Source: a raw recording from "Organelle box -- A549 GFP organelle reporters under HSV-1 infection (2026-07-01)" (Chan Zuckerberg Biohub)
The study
Live A549 human lung adenocarcinoma cells, each well carrying one GFP-tagged organelle marker, are filmed uninfected or infected with mCherry-tagged herpes simplex virus 1 (MOI 3) on a spinning-disk confocal.

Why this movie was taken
It is one of 9 uninfected control fields, all from well A4, for comparison with 16 infected fields in well B4; fields of one well may overlap and are not independent replicates. Nobody chose it for what it shows. Top left: GFP-tagged ACTB (actin cytoskeleton marker), a maximum projection that may not span the cells' whole depth. Top right: label-free phase, one plane, reconstructed from brightfield. Bottom left: the virus's mCherry channel, one plane; no virus was added to this well. Bottom right: Hoechst (DNA), one plane. Seven frames at 0, 3, 6, 9, 12, 15 and 18 h, timed from virus addition to the infected wells; 0.351 µm per pixel. Cells can move, divide or detach unseen between frames. Fluorescence is reduced in size, with fixed contrast and gamma 0.7; the brightest parts can saturate. No correction for bleaching, drift or focus.

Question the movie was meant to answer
What do the actin marker, cell shape, cell number and nuclei do over 18 h without virus, as a baseline for the infected well?

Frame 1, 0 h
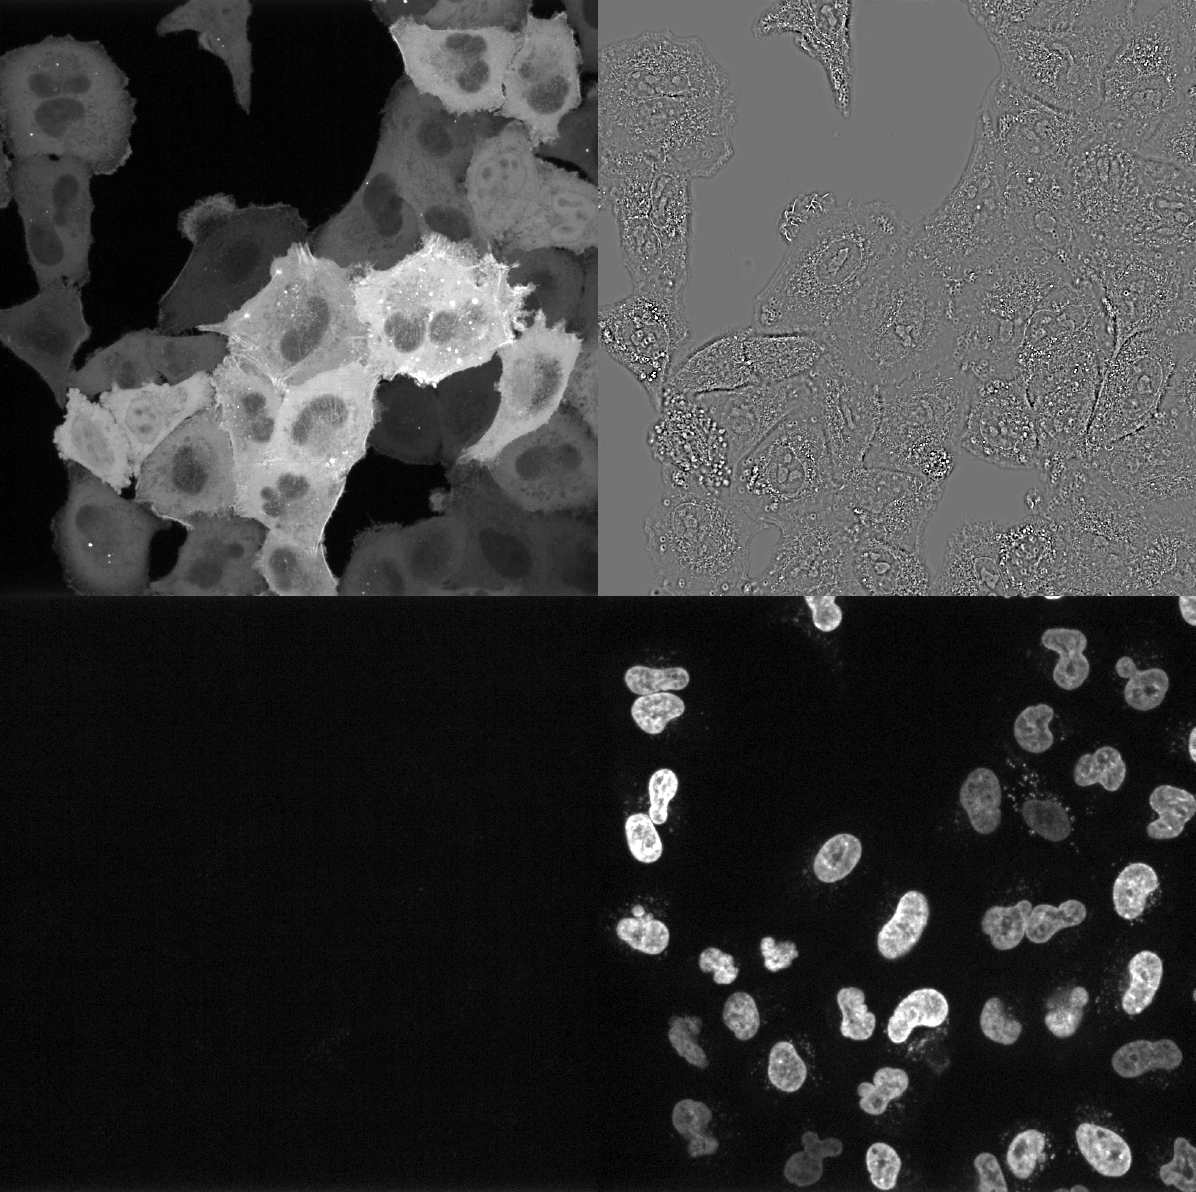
These A549 cells are flat, adherent lung carcinoma cells that continually exchange actin monomers with filaments. Cortical networks, protrusions and contractile bundles let them spread, pull on neighbours, migrate and round up to divide. GFP-ACTB labels both monomer and filament, so a brighter cell may simply express more of it. HSV-1 is known to remodel actin and nuclei and make cells round up. This virus-free field should show how much of that growth, crowding, marker expression and imaging could produce on their own.

At 0 h the cells form a spread, incomplete sheet bordering open substrate. GFP-ACTB is mostly diffuse in the cytoplasm and varies widely between cells. The brightest cells have edge spikes, probably filopodia or retraction fibres, and puncta of uncertain identity. Most nuclei exclude the marker, though a few match the cytoplasm.

Hoechst shows interphase chromatin and no clear mitotic figure. Two small, crumpled nuclei in adjacent dim cells are probably recent daughters. Many other nuclei are kidney-shaped, lobed or paired, so irregular nuclei occur here without virus; earlier faulty divisions are one possible cause. Faint perinuclear Hoechst specks could be dye in lysosomes or extranuclear DNA. The mCherry channel is dark, as expected without virus.

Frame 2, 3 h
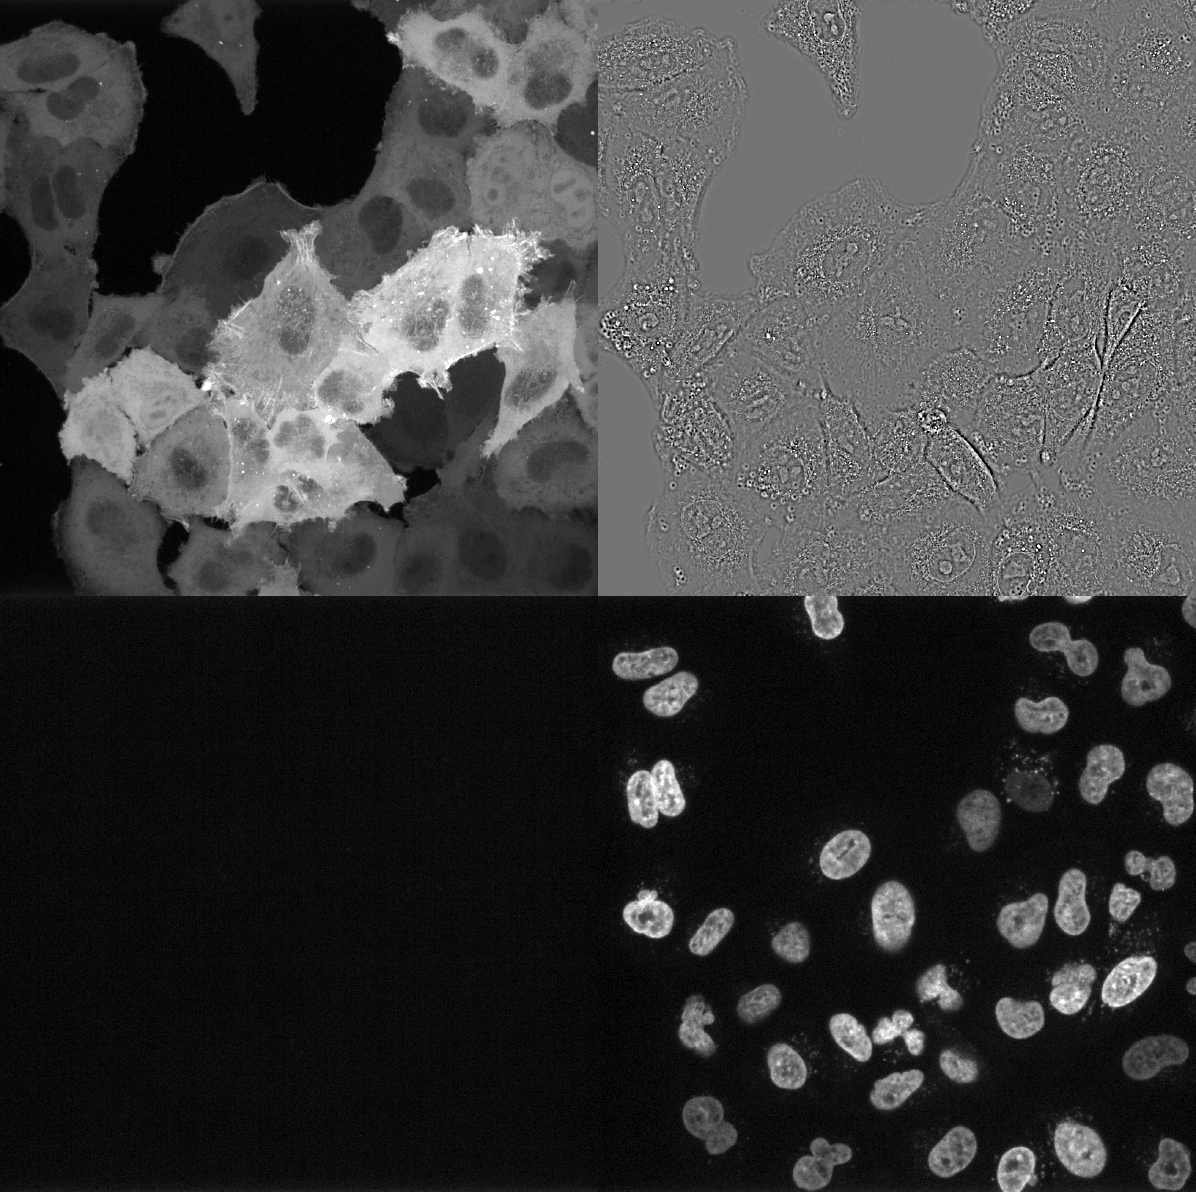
The cells are spreading and rearranging into open substrate. The gap low in the field has nearly closed as the bright cluster's cells and their dim neighbours extended into it. A dim cell at the upper gap has broadened into a smooth, lamellipodium-like front, probably driven by branched actin assembly. The brightest cells keep their spikes, and one draws out a tapered, filament-rich protrusion.

The two small, crumpled nuclei are smoother and the more elongated one has filled out, supporting recent division. In the cluster, a bright cell with a large kidney-shaped nucleus has very probably divided: two similarly bright cells now meet at a GFP-dense point, each with a lobed nucleus, so nuclei can reform misshapen after mitosis. Near the right side, another large nucleus is replaced by a two-lobed nucleus and a third small, bright one in a compact, phase-outlined neighbour. Their summed DNA signal roughly matches the parent's, favouring division, perhaps with uneven segregation. Both mitoses fell between frames.

Several bent nuclei have become oval, including a three-lobed one in the cluster, so cytoskeletal forces may impose some of these shapes. The brightest area's touching nuclei have moved apart, and a phase-visible border runs between them, so these are probably two apposed cells. mCherry remains dark.

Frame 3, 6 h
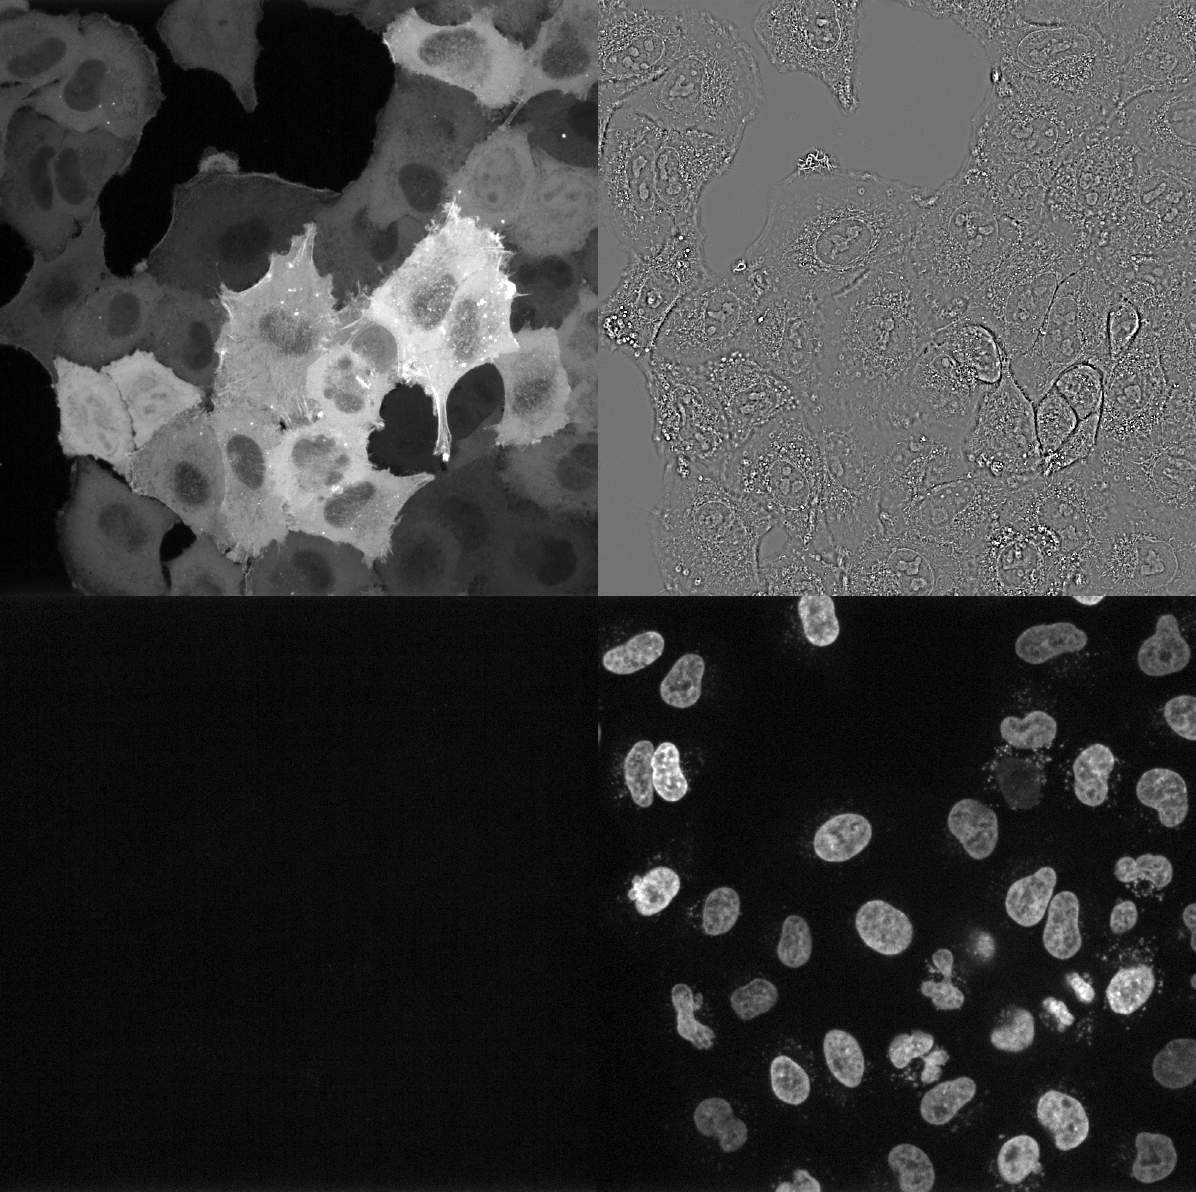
A dim cell in the lower right has very probably divided: where one lobed nucleus lay, two small, bright, condensed chromatin masses now sit apart, each in its own compact phase-outlined cell. This looks like late mitosis or early G1, before the daughters decondense and flatten. Mitosis itself fell between frames.

The brightest pair of cells has shifted away from a long, actin-rich tail, probably a trailing process still held by adhesions. Their nuclei lie close together again, but a sharp phase line separates them. The dim cell at the upper gap keeps a broad front edged by a thin actin-rich line. A crumpled, GFP-rich fold has formed on that front. A larger one stood there at 0 h and was gone at 3 h, so this is probably a transient membrane ruffle.

The dumbbell nucleus at upper right has become one smooth oval, further evidence that lobing can reverse. Near the right side, the two-lobed nucleus has drawn together, while the small nucleus beside it stays in its own teardrop-shaped cell, which supports a division there by 3 h. Another compact, dimmer cell sits rounded among the bright cluster with its nucleus out of focus, so it probably lies partly above its neighbours. mCherry remains dark.

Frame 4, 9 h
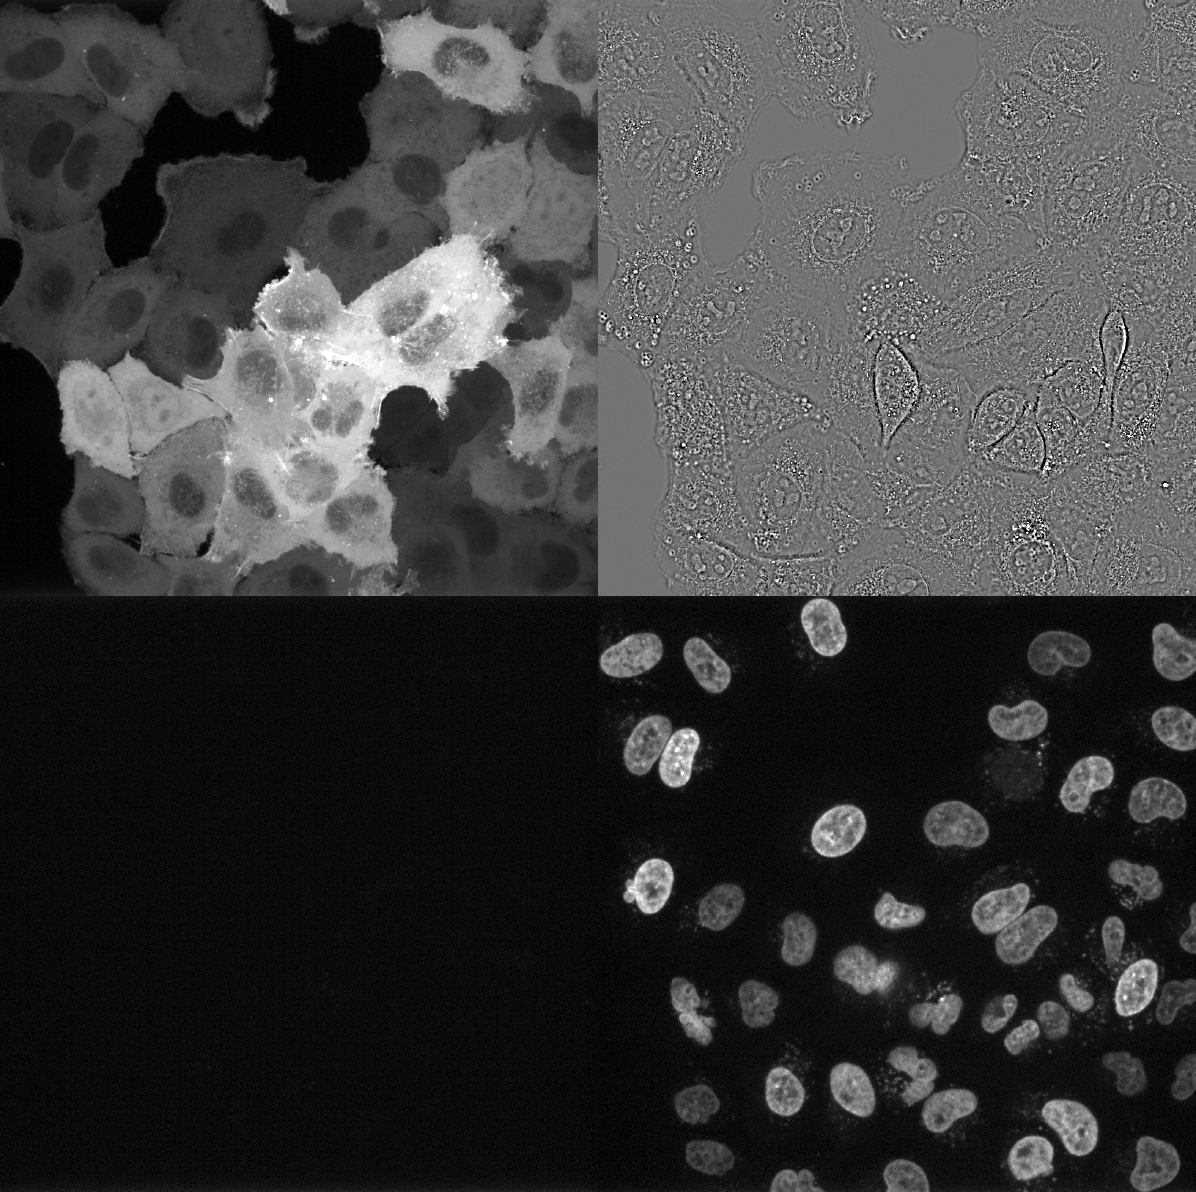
Proliferation now outpaces every other change. The dim cell beside the 6 h daughters has very probably divided too: its single nucleus is replaced by two small ones in adjoining compact cells. The earlier pair has larger, less condensed chromatin, supporting mitotic exit. A large GFP-bright cell has also apparently divided, since its one oval nucleus gives way to two smaller nuclei in separate cells. At lower left, a dumbbell nucleus has become two nuclei with roughly equal halves of its DNA signal, in two cells with a clear border. All these mitoses fell between frames, so pairing is inferred.

The brightest pair has drawn in its long tail to a short stub, probably as rear adhesions released and actomyosin contracted. A phase-visible border still runs between its two nuclei, so this is two cells moving together.

The tapered cell above the upper gap has spread and met its neighbours, narrowing the gap. The crumpled fold on the gap cell's front is gone, and a similar one has formed on the tapered cell's edge, as expected of short-lived ruffles. mCherry stays dark, so rounded, compact cells and small nuclei occur here without virus.

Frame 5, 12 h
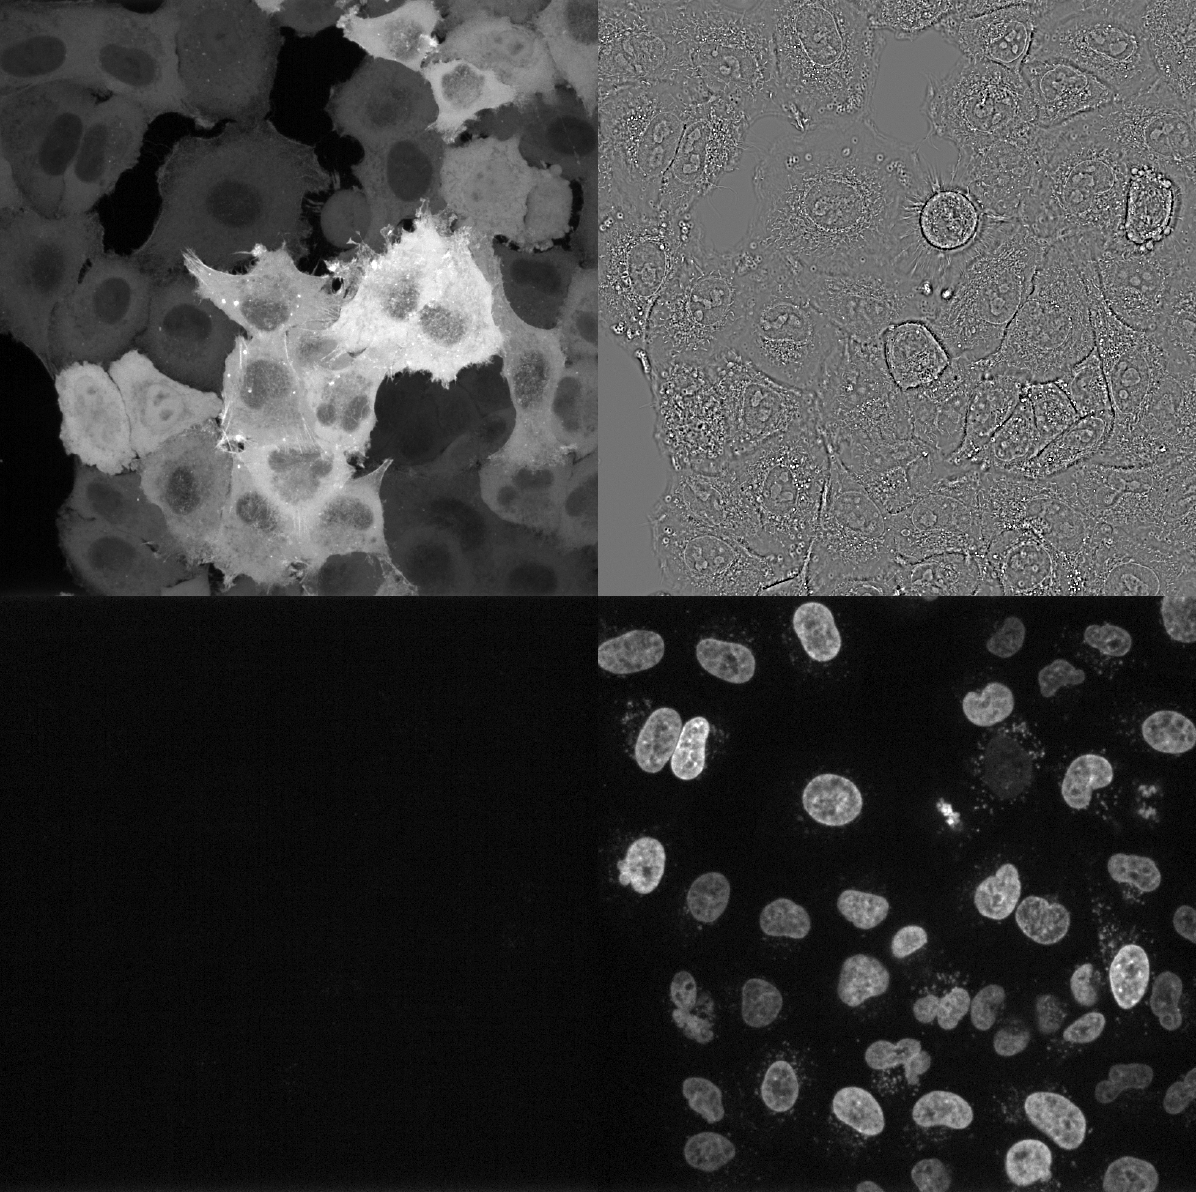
Mitosis itself is now caught. The dim cell beside the upper gap has rounded up, its large bent nucleus replaced by a small, intense, plate-like chromatin mass, probably in metaphase. Spread GFP-ACTB fills it evenly, fitting nuclear envelope breakdown. Phase-visible radial threads, probably retraction fibres, tether it to the substrate its withdrawal has exposed. In other cells, such rounding depends on cortical actomyosin tension and swelling pressure (PMC7423972).

A second GFP-positive cell near the right side is very probably in anaphase. Its bent nucleus is replaced by two small, parallel chromatin masses of equal size and brightness, about 8 µm apart, faint perhaps because most of the chromatin lies outside the DNA plane. Blebs cluster at the two ends of the cell, beyond the chromatin. In other cells, actomyosin is cleared from the poles at anaphase (PMC8490981), which would let pressure push out such blebs.

The large GFP-bright cell at upper right has very probably divided, leaving two similarly bright, smaller cells. The dim gap cell has spread to nearly bridge the gap. The brightest pair is broader, its two nuclei divided by a sharp phase-visible border. With mCherry dark, rounding and blebbing occur here without virus.

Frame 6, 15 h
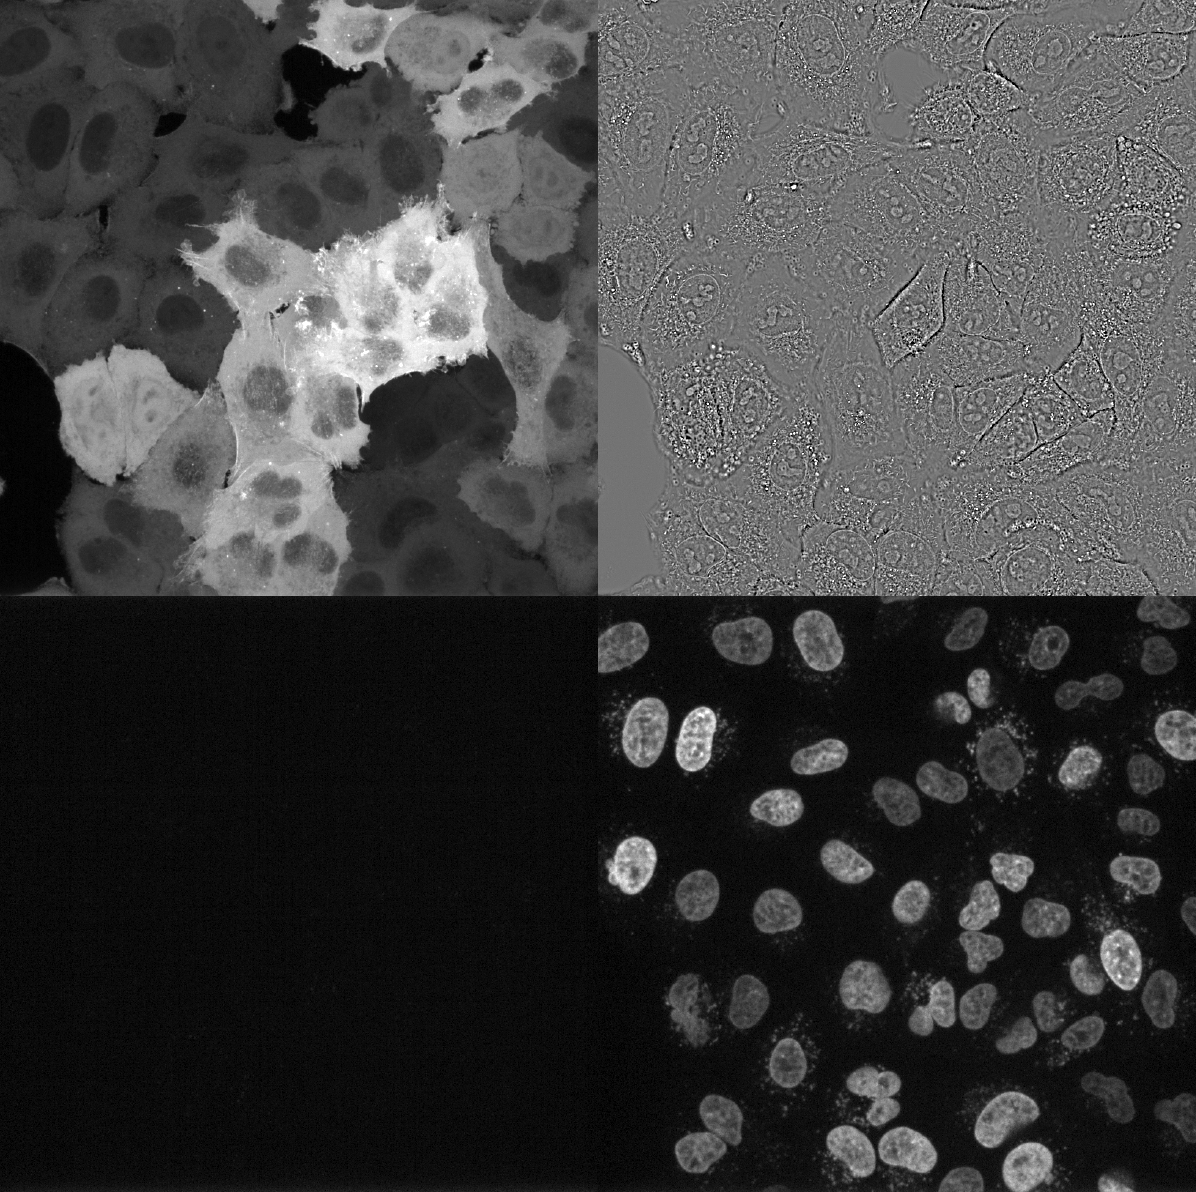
A burst of division has added cells and nearly sealed the upper gap. The metaphase cell has produced two flat, dim daughters with similar, decondensed nuclei, so anaphase, cytokinesis and respreading all fit within 3 h. The anaphase cell near the right side is now two intact GFP-positive cells with one nucleus each, their margins still beaded with blebs.

The gap cell has very probably divided too: two smaller nuclei with about half its DNA signal each replace its large oval one, and its descendants spread across the former gap. A dim cell above has likewise given way to two small nuclei in compact, granular cells. Where the brightest pair of cells held one nucleus each, four smaller nuclei now lie, with phase-visible borders between them. Both cells have therefore probably divided in the same 3 h, leaving about four cells that share their high GFP-ACTB level.

One GFP-bright cell, itself a recent daughter, now has its lobed nucleus stretched into a thin-waisted dumbbell, so nuclear distortion also arises here. mCherry remains dark.

